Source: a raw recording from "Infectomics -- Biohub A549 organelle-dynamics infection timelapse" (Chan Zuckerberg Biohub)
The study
Live A549 human lung adenocarcinoma cells carrying a fluorescent organelle reporter are imaged in 3D over time on Mantis, a combined label-free and light-sheet microscope. With this marker the archive holds 30 fields of Zika virus infection at MOI 5 (five wells) and 6 uninfected control fields (one well).

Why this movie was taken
It is one field of a collection recording organelle dynamics during infection, not chosen for what it shows. This field is Zika, MOI 5. Left panel: fluorescence, green = TOMM20 (mitochondria), magenta = pAL17 (viral infection reporter). The record does not explain how pAL17 works; from general knowledge, flavivirus sensors of this kind are anchored in the endoplasmic reticulum and move into the nucleus once the viral protease cuts them. Right panel: label-free phase of the same field, one plane. 61 frames, 30 min apart, from 5 h to 35 h after infection (taking the archive's 'hours post perturbation' as the first frame); 0.227 µm per pixel. Fluorescence is a projection that may not span the cells' whole depth, shown at fixed contrast with gamma 0.7; the brightest parts can saturate. No correction for bleaching, drift or focus was added.

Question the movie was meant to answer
Do mitochondria, the reporter's brightness and location, and cell shape and number change over this period, and if so when and in which cells?

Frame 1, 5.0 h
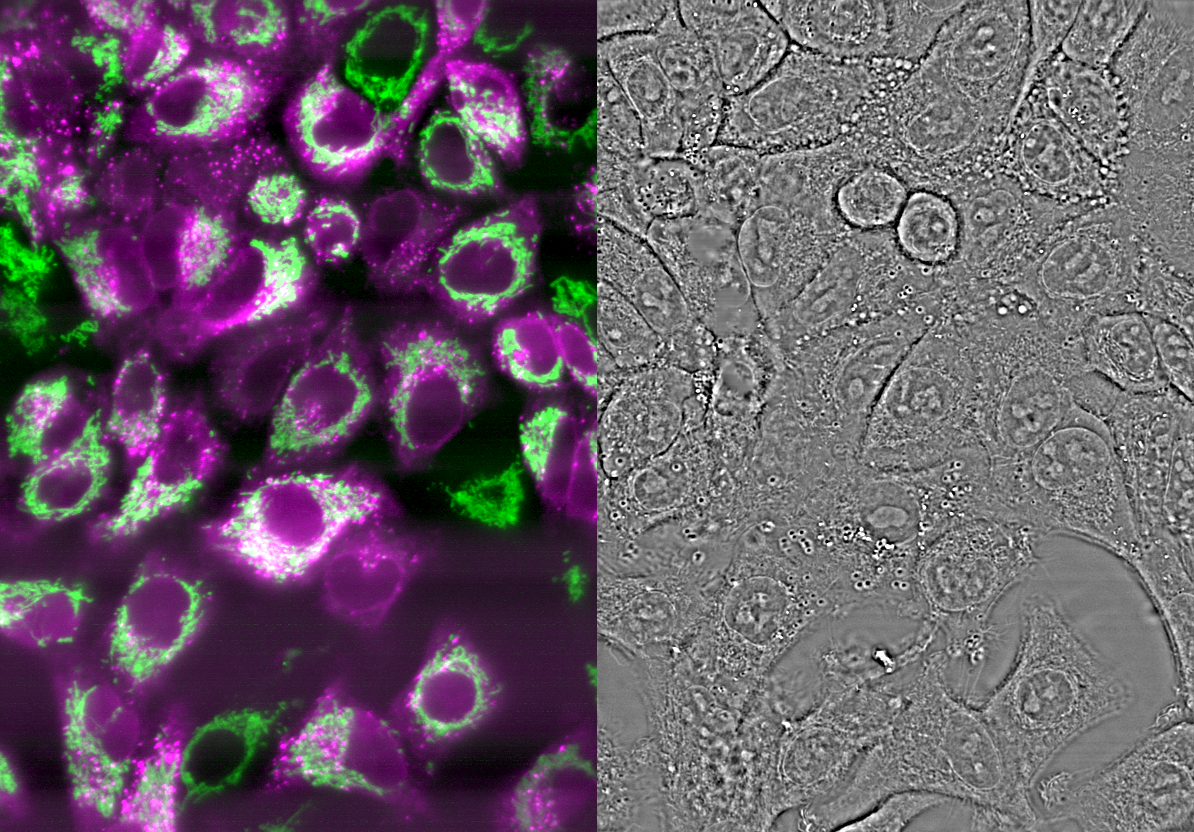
These A549 cells, derived from human lung epithelium, are an almost confluent sheet early in Zika infection, and most still look healthy. TOMM20, a receptor of the import machinery in the mitochondrial outer membrane, shows threadlike mitochondria packed around the nucleus and reaching into the cytoplasm. Label-free phase shows spread cells with smooth nuclei and clear nucleoli. Two rounded neighbours hold compact mitochondria; in one of them TOMM20 already arcs around a clear centre, so an interphase nucleus is likely and it is not in mid-mitosis. They may be recent daughters, or poorly attached or stressed cells.

Zika enters by endocytosis, and its RNA is translated and replicated on endoplasmic reticulum membranes, which contact mitochondria. The experiment asks whether that takeover alters mitochondria and cell survival. If pAL17 works like related sensors, viral protease would release it from the reticulum into the nucleus.

pAL17 level already differs greatly between cells: a few show TOMM20 with almost no pAL17, while others carry it strongly in the cytoplasm, in puncta and diffusely over the nucleus. At 5 h little viral protease is expected, so this probably reflects unequal expression and baseline leakage or out-of-focus signal rather than infection; the puncta could be reporter aggregates or lysosomes. A rise in nuclear relative to cytoplasmic signal within the same cell would be more informative than brightness alone.

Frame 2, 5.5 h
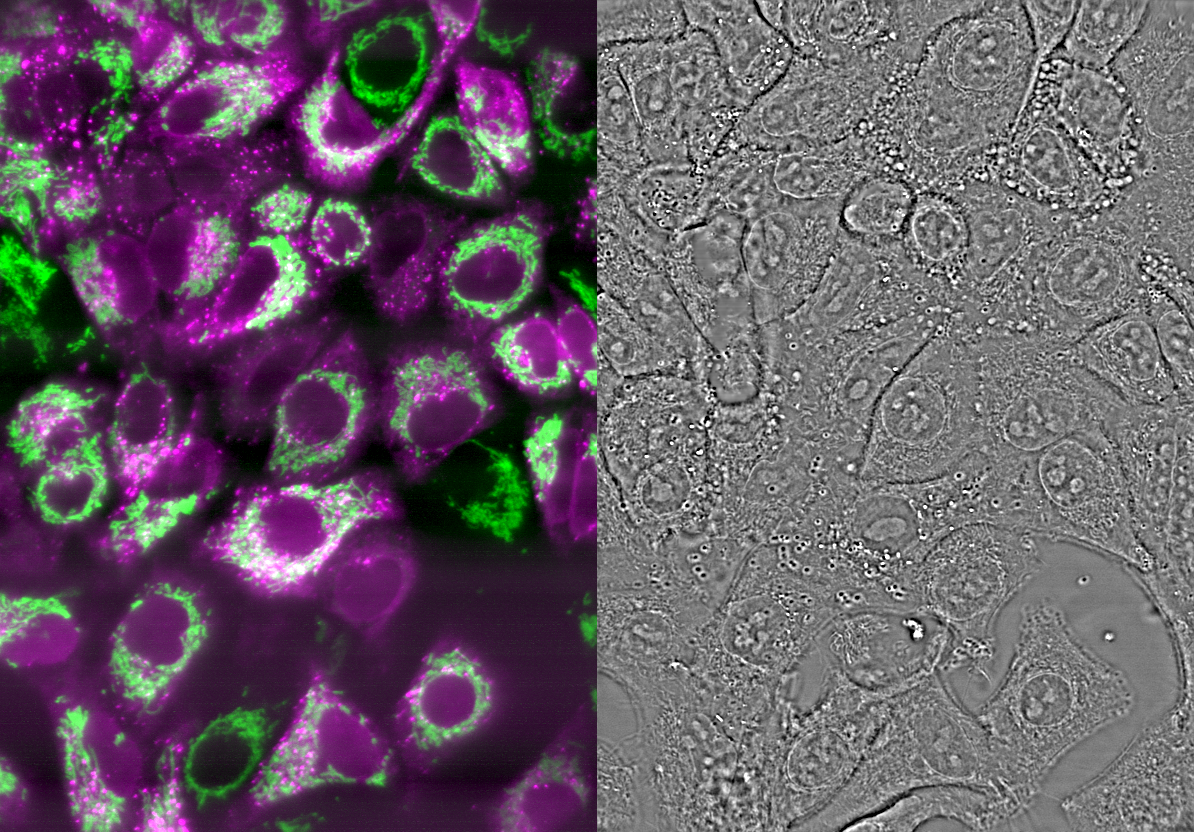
The two rounded neighbours stay compact, and nothing here shows them dividing or respreading. Their phase-dark rims look softer and nucleoli show in one, but pAL17 puncta also look sharper across several cells, so a small focus difference is enough to explain both. In that cell TOMM20 has gone from a partial arc to a nearly closed ring of short mitochondria around the nucleus, which fits mitochondria spreading around an interphase nucleus, or simply the ring coming into view. Recent division remains possible but would have come before the movie.

No consistent nuclear gain of pAL17 over cytoplasm appears, so the reporter gives no sign yet of viral protease activity. Elsewhere mitochondria remain threadlike and perinuclear. One cell nearly lacking pAL17 has shifted its network to one side of the nucleus and shows a thin mitochondrial strand, probably ordinary transport along microtubules.

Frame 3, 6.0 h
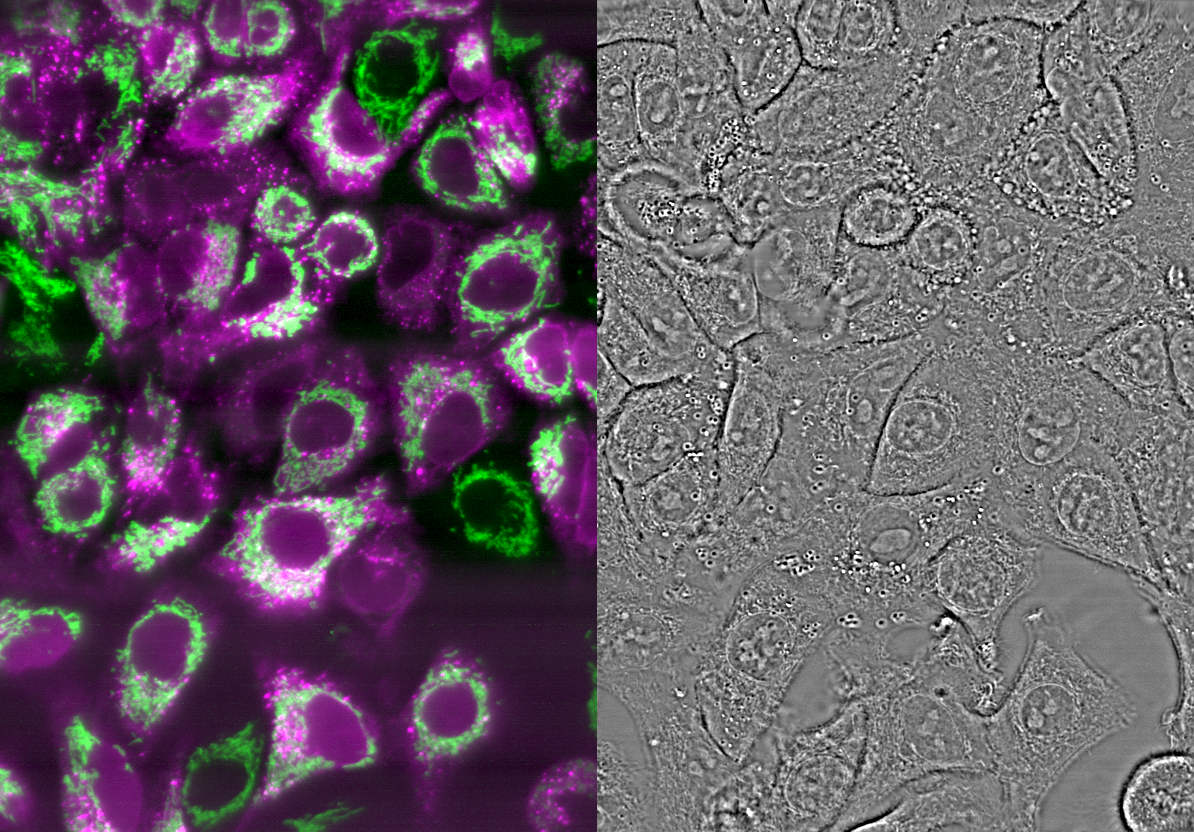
The cells are still remodelling in ways healthy A549 cells do, with no sign yet of viral takeover. The second of the two compact neighbours now shows a TOMM20 ring around a clear centre, as the first did earlier, so both probably have interphase nuclei. Both remain compact and dark-rimmed.

At the margin of the open gap, a previously flat cell has rounded into a sphere within 30 minutes, its pAL17 puncta still visible. Entry into mitosis is likely, though detachment would look similar until it divides or respreads.

The cell nearly lacking pAL17 has spread its threadlike mitochondria from one side to almost encircle the nucleus, reversing the earlier shift. A neighbour of the compact pair has gathered its thick mitochondria toward one end, leaving a separate clump across the nucleus. Both probably reflect microtubule transport and cell movement. pAL17 shows no consistent nuclear gain over cytoplasm.

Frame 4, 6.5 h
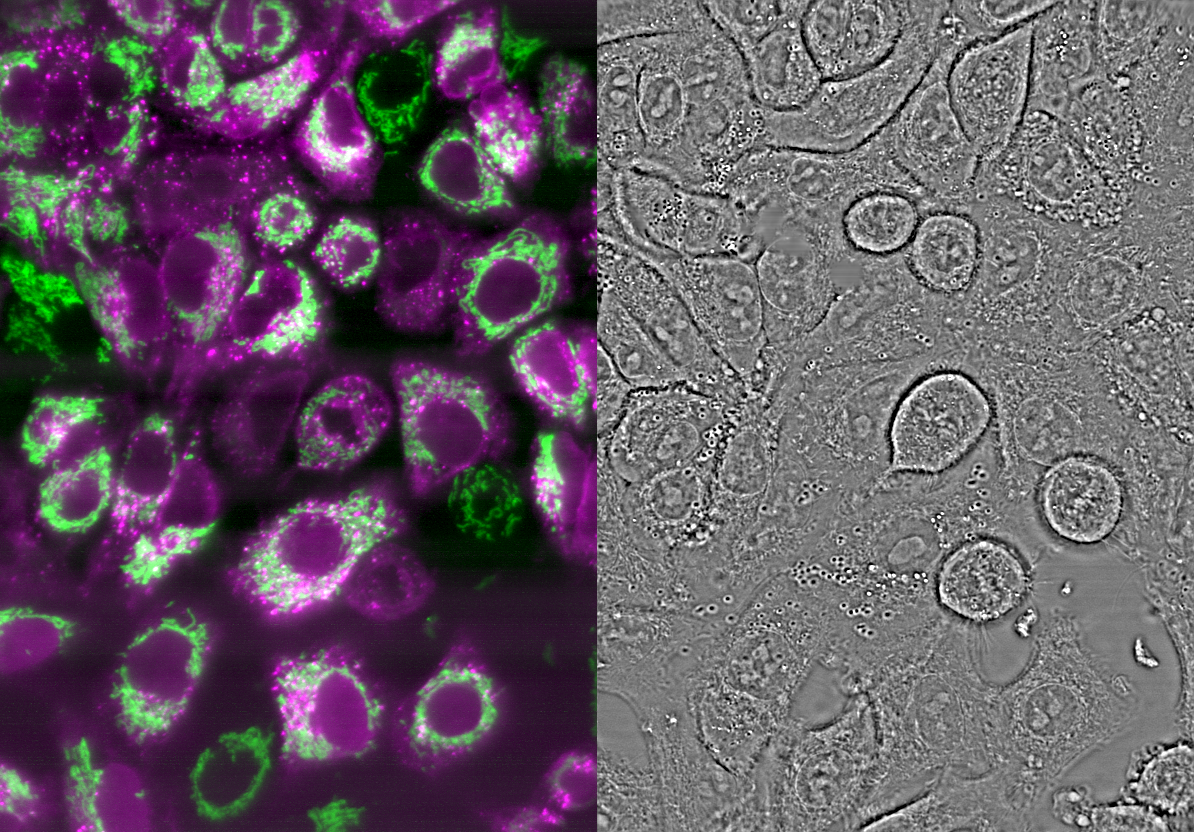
Several cells have rounded up within half an hour, more than at any earlier step. Three near neighbours by the open gap now have bright phase rims, one still attached by thin retraction fibres and another tapering to a tail. In a rounded cell nearly lacking pAL17, TOMM20 has changed from a perinuclear ring to scattered short threads across the body. In the tailed cell, mitochondria and pAL17 puncta have closed in on a small, irregular dark centre, and the diffuse nuclear pAL17 signal is gone. Nuclear envelope breakdown at mitotic entry would explain both, though chromosomes are not labelled and rounding alone could produce similar patterns.

A cell further up has also withdrawn a long process, so contraction from a shared stress remains possible. The original compact pair is unchanged apart from sharper rims and still holds its TOMM20 rings, which argues that these two are simply poorly spread rather than passing through division. pAL17 still shows no consistent nuclear gain that would suggest viral protease.

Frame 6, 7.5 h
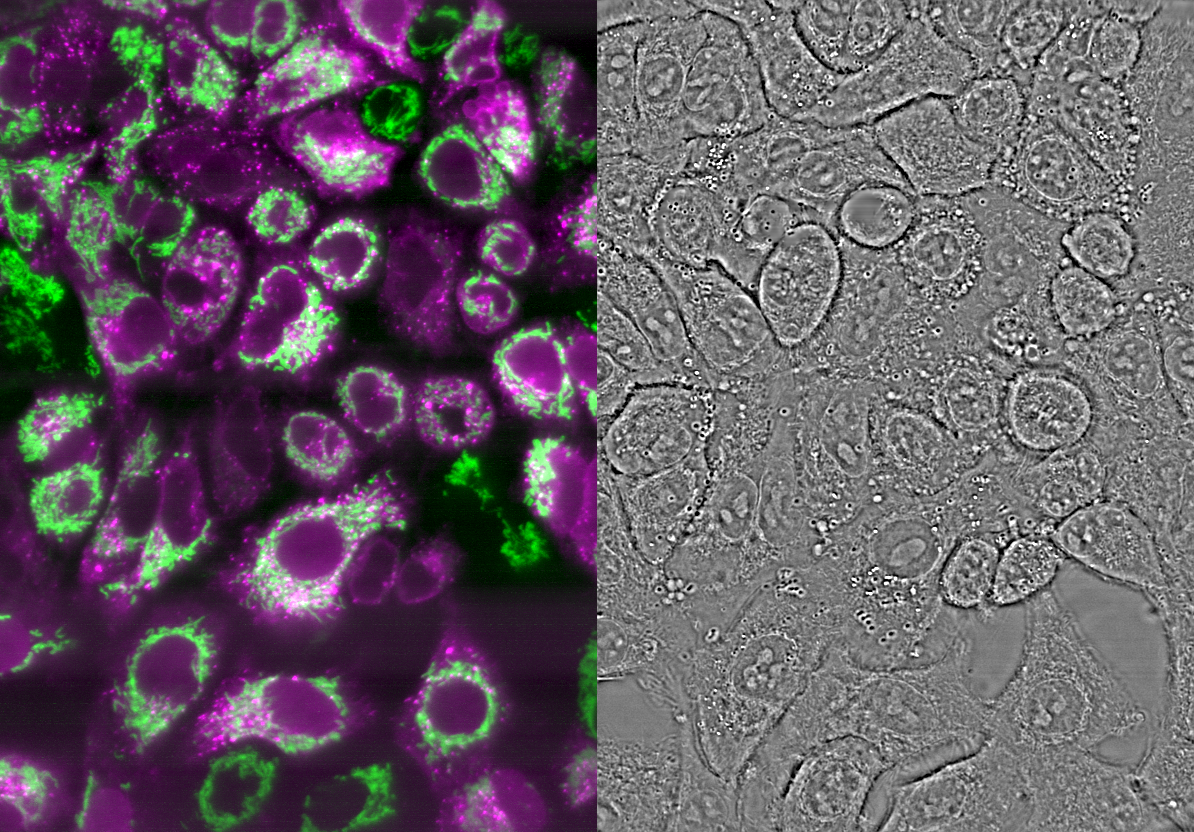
Mitosis explains the rounding: all three rounded cells by the open gap became pairs by 7.0 h, so shared stress is now an unlikely cause there. A fourth cell, flat at 6.5 h with a TOMM20 ring, rounded and then split within the hour. Each daughter inherits part of the mitochondrial network.

The tailed cell's daughters are the fastest to recover: by 7.5 h they have flattened, and TOMM20 rings surround smooth nuclei that again hold diffuse pAL17. Their nuclear-to-cytoplasmic ratio, about 0.5–0.6, is no higher than the mother's 0.65–0.7 before rounding, so this is a return to baseline. It probably reflects nuclear re-formation and re-import of a soluble pool, and nuclear pAL17 alone cannot be read as viral protease activity. The daughters nearly lacking pAL17 have separate TOMM20 clumps linked by a thin strand, perhaps mitochondria left in the bridge between them. The third pair remains compact.

Two more cells have rounded, with TOMM20 and pAL17 puncta crowded around dark centres, probably entering mitosis. The original compact pair persists, with nucleoli visible in one. Zika has not visibly blocked division.

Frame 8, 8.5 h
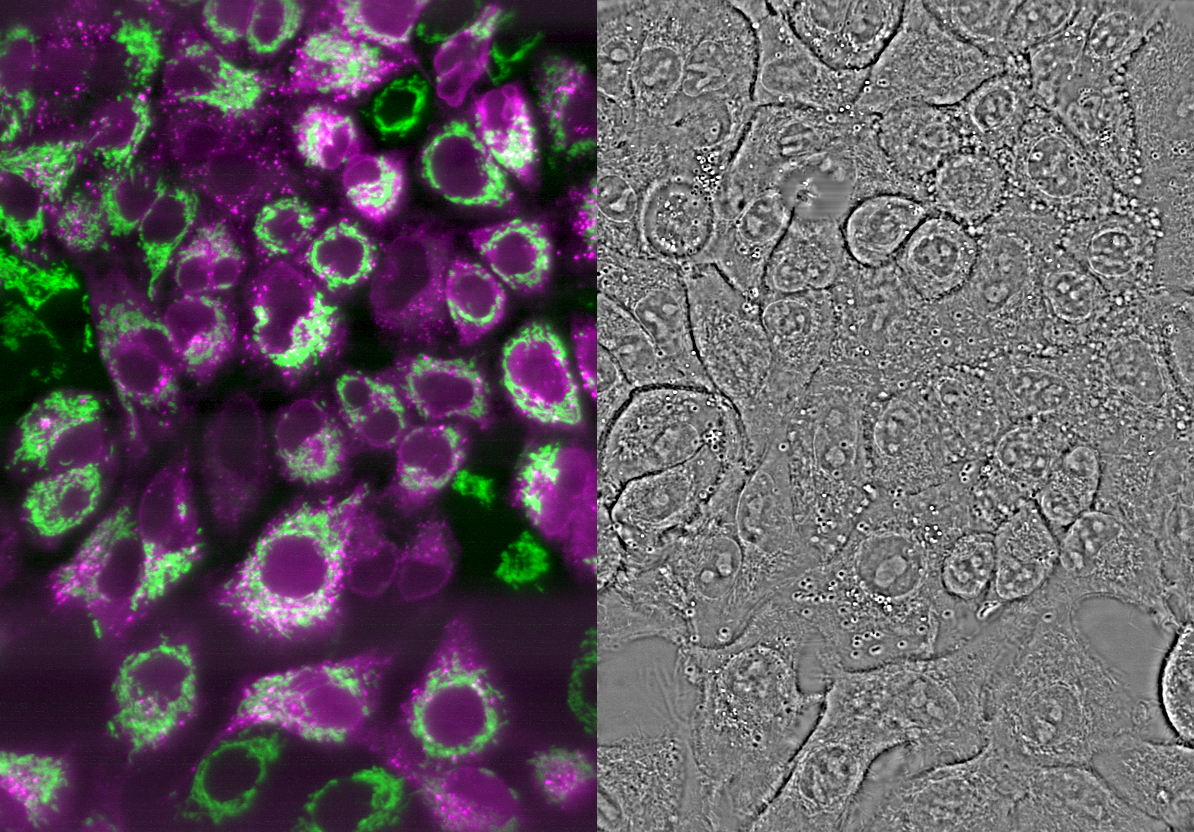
Cell division continues through this interval: the two rounded cells I called probably mitotic have each split by 8.0 h and begun to recover by 8.5 h. As their nuclei re-form, diffuse pAL17 again fills rounded nuclear areas and TOMM20 threads gather beside or around them. One daughter shows two adjoining nuclear compartments, perhaps a lobed nucleus or a segregation error.

A cell rich in pAL17, still angular at 7.5 h, is replaced by two compact cells by 8.0 h. It was probably already in mitosis, since phase showed no distinct nucleus. Another recently separated pair has flattened, with nucleoli and TOMM20 rings. The pair beside the gap remains compact but has visible nucleoli.

The cell with thick mitochondria has drawn them further to one end, leaving the opposite nuclear region almost clear. This persistent asymmetry could be transport or early stress; it is not widespread. Nuclear pAL17 recovery follows division, so viral protease activity remains unsupported.

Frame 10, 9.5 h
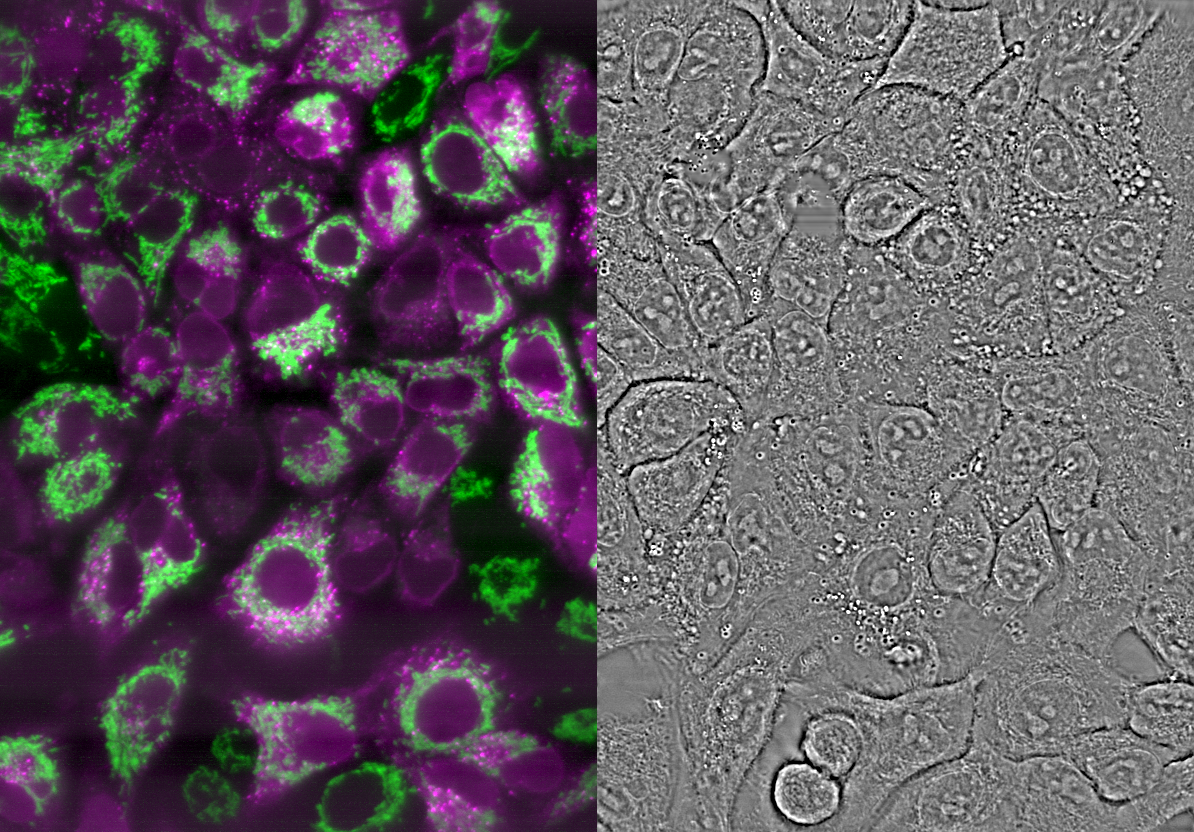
Division is still going on beside the open gap. A pAL17-poor cell, flat at 8.5 h with a TOMM20 ring, had rounded by 9.0 h and split into two touching spheres by 9.5 h. Its ring first broke into dispersed short pieces, and each daughter now holds a dim cluster, so mitochondria were shared between them. The dimness probably reflects rounding out of the imaged depth rather than TOMM20 loss.

Another rounded cell across the gap became two by 9.0 h, and by 9.5 h both daughters had flattened with visible nuclei, showing that adhesion can recover within 30 minutes.

The bright pAL17 pair from the earlier division has moved apart and kept diffuse nuclear signal, with mitochondria gathered to one side of each nucleus. The cell with thick mitochondria has compacted them further to one end, but its nucleus is not clearly abnormal, so a viral cause remains unproven. Non-dividing cells show no consistent nuclear pAL17 gain.

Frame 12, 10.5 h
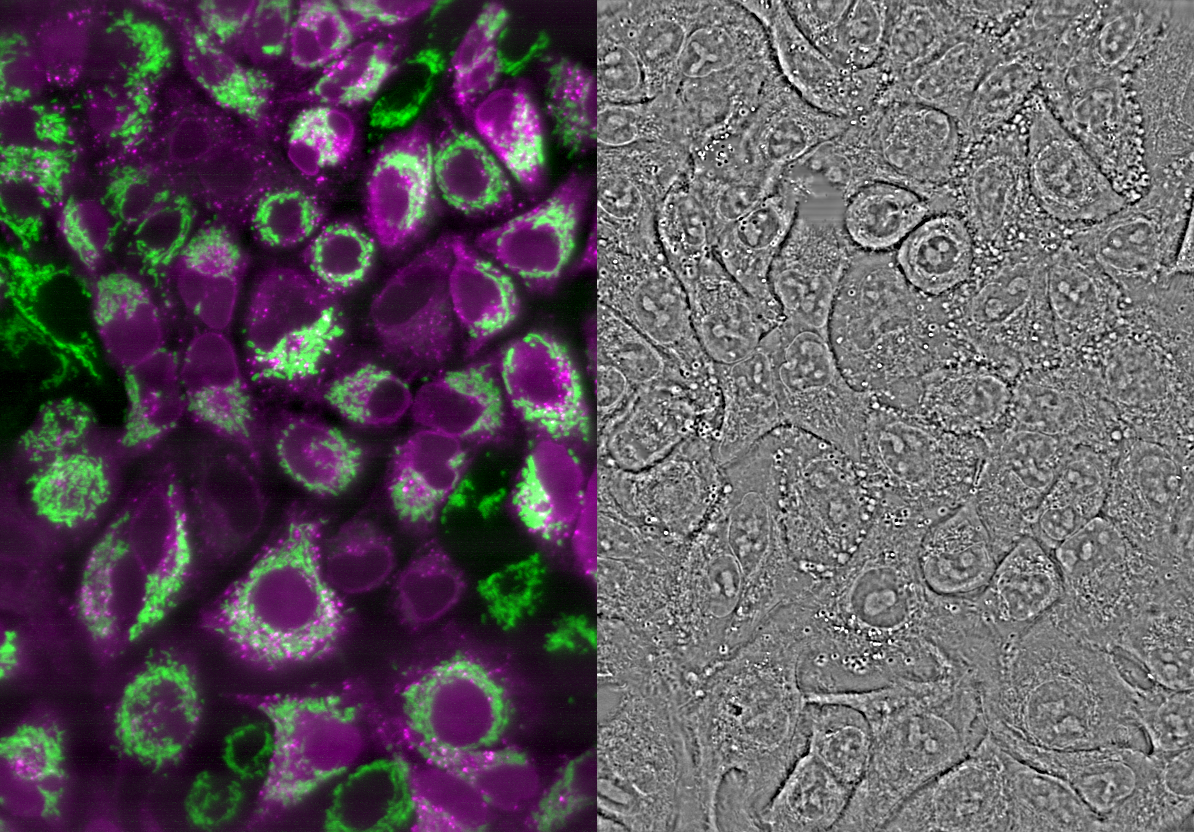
Division is still finishing normally, with no sign of viral arrest. The pAL17-poor pair that had just split flattened within an hour, with nuclei and nucleoli visible. Each daughter now has a TOMM20 ring in place of the earlier dim cluster, supporting my view that rounding, not TOMM20 loss, caused the dimness. A broad pAL17-rich cell near the upper edge is replaced by two smaller nucleated cells, so it probably divided. Near the left edge, another cell became a sphere with scattered short mitochondria by 10.0 h and had begun to elongate by 10.5 h, its mitochondria in two loose groups; it is probably dividing.

Non-dividing cells reposition mitochondria within 30–60 minutes: one turns a cap at one end of its nucleus into a strip alongside it, and another spreads a one-sided clump around its periphery. Microtubule transport and shape change probably drive both. The thick-mitochondria cell keeps its one-sided network without further collapse. The two compact, sharp-rimmed neighbours present since 5 h retain nucleoli and TOMM20 rings, so they are not in mitosis. pAL17 shows no convincing nuclear shift outside division.

